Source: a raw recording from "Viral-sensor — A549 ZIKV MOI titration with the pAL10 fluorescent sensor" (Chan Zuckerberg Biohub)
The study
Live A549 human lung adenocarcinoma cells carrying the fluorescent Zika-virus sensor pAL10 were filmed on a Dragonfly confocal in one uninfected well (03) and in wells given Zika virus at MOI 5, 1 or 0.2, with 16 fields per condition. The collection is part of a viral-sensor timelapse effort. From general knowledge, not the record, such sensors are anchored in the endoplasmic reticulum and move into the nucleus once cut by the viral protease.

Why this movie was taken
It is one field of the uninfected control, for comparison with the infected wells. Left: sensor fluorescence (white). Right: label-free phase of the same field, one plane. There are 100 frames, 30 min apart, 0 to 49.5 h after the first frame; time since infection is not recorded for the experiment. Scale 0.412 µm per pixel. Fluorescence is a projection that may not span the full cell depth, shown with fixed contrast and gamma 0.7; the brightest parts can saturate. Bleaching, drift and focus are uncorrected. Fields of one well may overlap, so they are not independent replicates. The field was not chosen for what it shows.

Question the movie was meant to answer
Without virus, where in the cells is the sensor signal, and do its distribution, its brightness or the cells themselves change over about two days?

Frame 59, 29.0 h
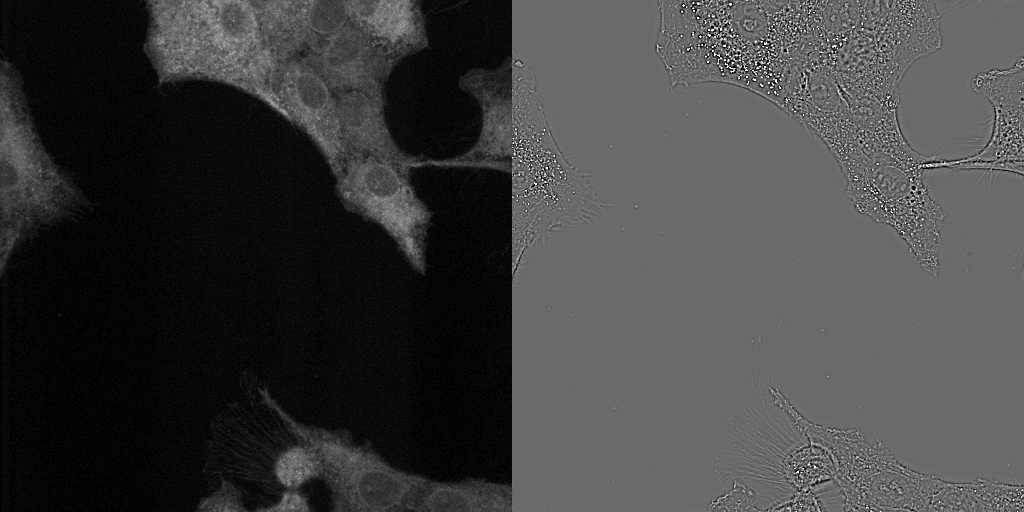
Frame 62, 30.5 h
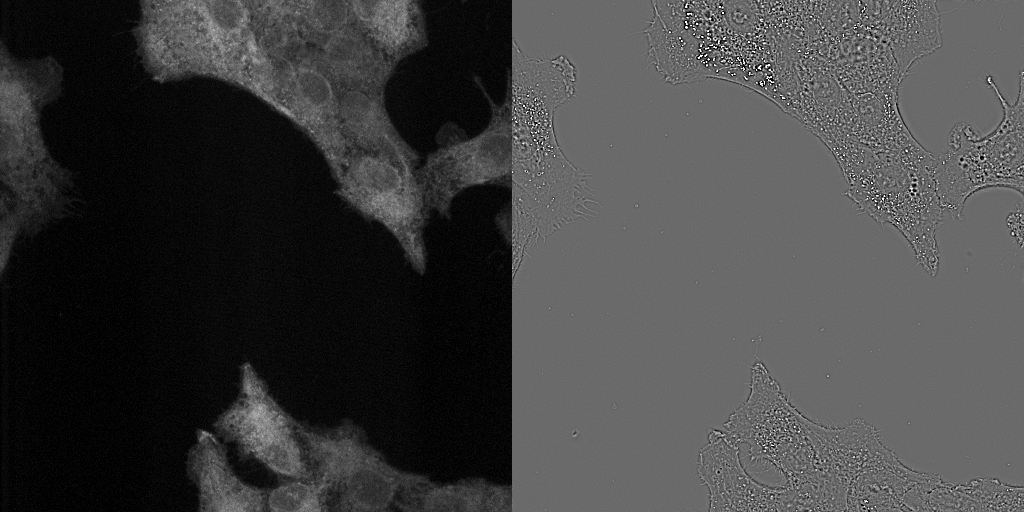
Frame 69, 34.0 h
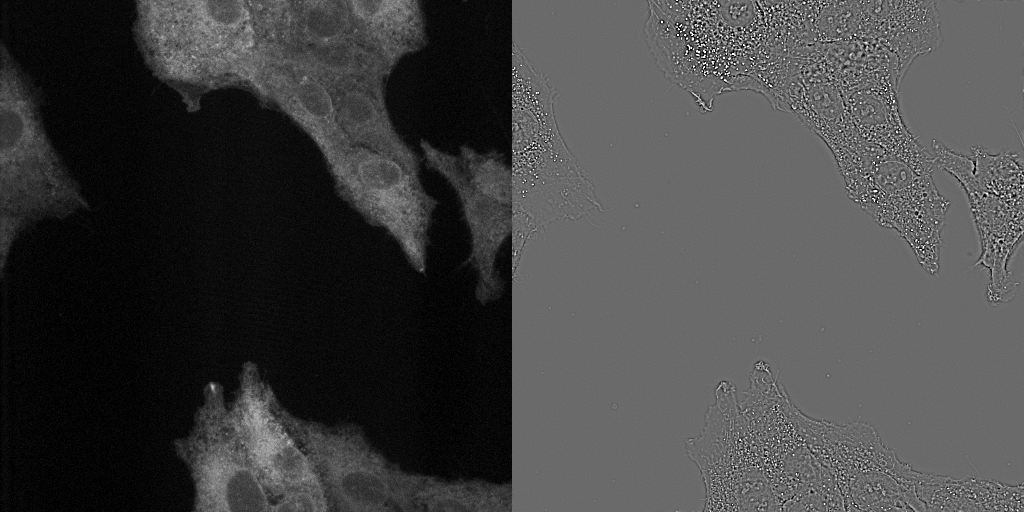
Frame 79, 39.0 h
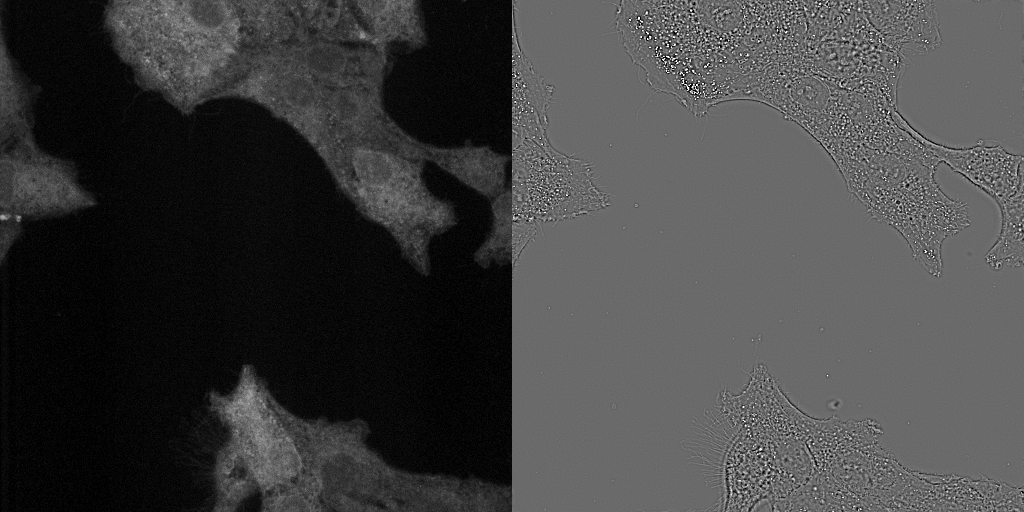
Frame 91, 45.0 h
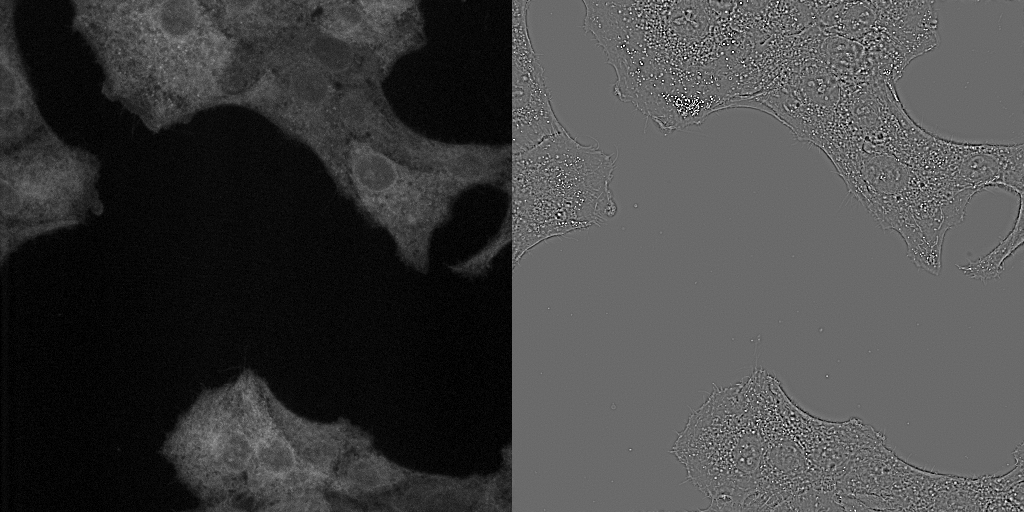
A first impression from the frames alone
Sensor lights up retraction fibres and thin spikes, where little ER is expected. Seen: the sensor channel resolves dozens of fine fibres left by rounding cells, plus single thin spikes on spread cells. Established: retraction fibres are thin plasma-membrane and actin tubes that usually hold little or no ER. Inference: part of the uncut pAL10 may be soluble, or on the plasma membrane, rather than ER-tethered. A soluble pool would have to be kept out of nuclei by size or export. This bears on the main question, because the notes attribute cytoplasmic signal mostly to ER and because only sensor at the right membrane can be cut normally. ER tubules entering the fibres, autofluorescence and the gamma of 0.7 remain possible.

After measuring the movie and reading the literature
Virus sensor also lights cells' hair-thin retraction fibres
A fluorescent Zika sensor thought to sit on an internal membrane also faintly lights the hair-thin threads that rounding cells leave behind, and some of it may therefore lie outside that membrane, but the movies cannot prove this or show where it is.

When a cell rounds up to divide, it stays tied to the dish by retraction fibres. The first reader saw these in the sensor channel and asked whether some sensor is off the ER, where it should be tethered.

The tests that would answer this cannot be run here: no sensor-free cells, no ER or membrane marker, no photobleaching, no raw stacks. What follows separates what is seen from what is guessed.

Seen: the fans of 3 of 3 cells named in the main movie are lit. With gamma removed, and fibres picked from phase so that fluorescence did not select them, fibres exceed gaps by 2.0 to 5.5 levels in 5 of 5 boxes, 9 to 17 times the null spread; empty field gives about zero. Fans reach about 3-15% of the chosen body region, unsaturated. Spikes are visible by eye. Nine of nine boxes in three other movies are also positive, and fibres appear by eye in all five opened. Boxes were placed on visible fibres, so no rate follows. Projection and resizing may blur and add haze, but would not make lines matching a separate phase channel.

Untested: the cause. One thin tongue of lamella is among the smoothest patches of its brightness, as expected for cytosolic or plasma-membrane sensor. That is one cell, and projection or resizing could smooth it. I put a non-ER pool at about 55%. Its place is undecided: fibre-to-lamella brightness suits both. Four of four dividing cells looked at show no obvious bright rim, against a large membrane pool. A nucleus reads about three quarters of nearby cytoplasm, so the claim that a soluble pool must be kept out of nuclei is not established.

Against this reading, fibre contrast did not rise with cell brightness, which leaves autofluorescence open. Fibres dimmed in the MOI 5 movie as nuclei brightened, but fibres in the uninfected movie dimmed by a similar factor, so that decline is not evidence of cutting. An automatic detector gave no support, though it also failed on visible fans.

The premise is unsafe as well: glioblastoma retraction fibres and migrasomes are reported ER-Tracker positive (PMC10826056). The nearest known result is that fluorescent proteins light retraction fibres and GFP traces cytoplasm into migrasomes (PMC11187097). What is left as new is only the sensor and cell line. Location does affect cutting of related reporters (PMC9640912; PMC12336820). The record says nothing about fibres.

Verdict: a real, repeatable and mostly ordinary sight; a caution against reading all cytoplasmic pAL10 as ER, not proof that it is not.

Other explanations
1. ER tubules or ER-derived material in the fibres (about 25%). For: sensor is mostly ER-like; ER-Tracker-positive retraction fibres and migrasomes are reported in glioblastoma (PMC10826056), so 'little ER is expected' is unsafe. Against: one smooth tongue.
2. Autofluorescence or channel crosstalk (about 17%). For: no sensor-free cells; fibre contrast did not follow cell brightness. Against: one phase-visible speck beside the f59 fan has no fluorescence (by eye, 1 of 1).
3. Display, projection or resizing artefact (about 3%). These could blur fibres, add haze to gaps (3.3-5.4 levels against background near 1), smooth the tongue and put ER light over nuclei. They would not make lines matching a separately acquired phase channel. Gamma 0.7 exaggerates but does not create the fibres.

Inside the main reading:
- Plasma membrane. For: related reporters use a transferrin-receptor transmembrane segment; its native protein reaches the surface (general knowledge). pAL10's design is unknown. Against: no bright rim in 4 of 4 dividing cells looked at, or at contacts (by eye).
- Cytosol. For: no bright rim; the nucleus at f99 reads 30.4 against cytoplasm 38.8, background 1.8, so exclusion from nuclei is not established, though out-of-focus ER may supply that. Against: a soluble sensor with an active nuclear signal should gather in the nucleus.

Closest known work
Nearest: PMC11187097 (passages read; review): retraction fibres were noticed because fluorescent proteins lit them, and GFP tracing (Ma et al. 2015, not opened) showed cytoplasm moving into migrasomes. Same: fibres lit by a fluorescent protein. Left as new: only that an ER-type flavivirus sensor does it in A549 cells.
- PMC10826056 (passages read): glioblastoma retraction fibres and migrasomes are ER-Tracker positive and carry ER-associated proteins. Same: ER-type label. Differs: cell type, migration; supports the ER rival.
- PMC9640912 (passages read): FlavER dengue reporter; a soluble version (FlavCyt) was not cleaved. Same sensor class; passages read do not mention fibres.
- PMC12336820 (passages read): ER subdomain and membrane proximity alter cleavage. No fibres in passages read.
- PMC11203561 (passages read): ER-to-nucleus PLpro sensor, baseline nucleus/cytosol ratio 1.20. Different virus.
- PMC5674152 (not opened; search text only): migrasomes release cytosolic components when fibres break.

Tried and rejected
- Two automatic whole-frame fibre detectors: did not single out visible fans; the second gave negative medians. Not usable as a positive or a negative.
- Edge against inner intensity, to find a constant autofluorescence term: intercepts 1.0 to 16.3, slopes 0.07 to 0.22 across movies, dependent on edge definition. Inconclusive.
- Edge signal over time: MOI 5 median 9.3 to 4.8, but an uninfected field also changed (8.9, 11.4, 5.1, 7.0). Not specific.
- Two misplaced lamella boxes gave CV 0.45 and 0.52; the tongue was then located from printed pixels.
- Dark chromatin or spindle as a test of soluble sensor: f100 minimum 10.0 against cell median 32.3; MOI 5 f28 gap 25 against cytoplasm 70. Chromatin excludes both pools and blur remains; undecided.
- Abandoned tracks in field_0_3_003001: 21-35 spots against 8-11 in a control box at f22-26. Cells cross the box before and after, so lifetime was not measured.

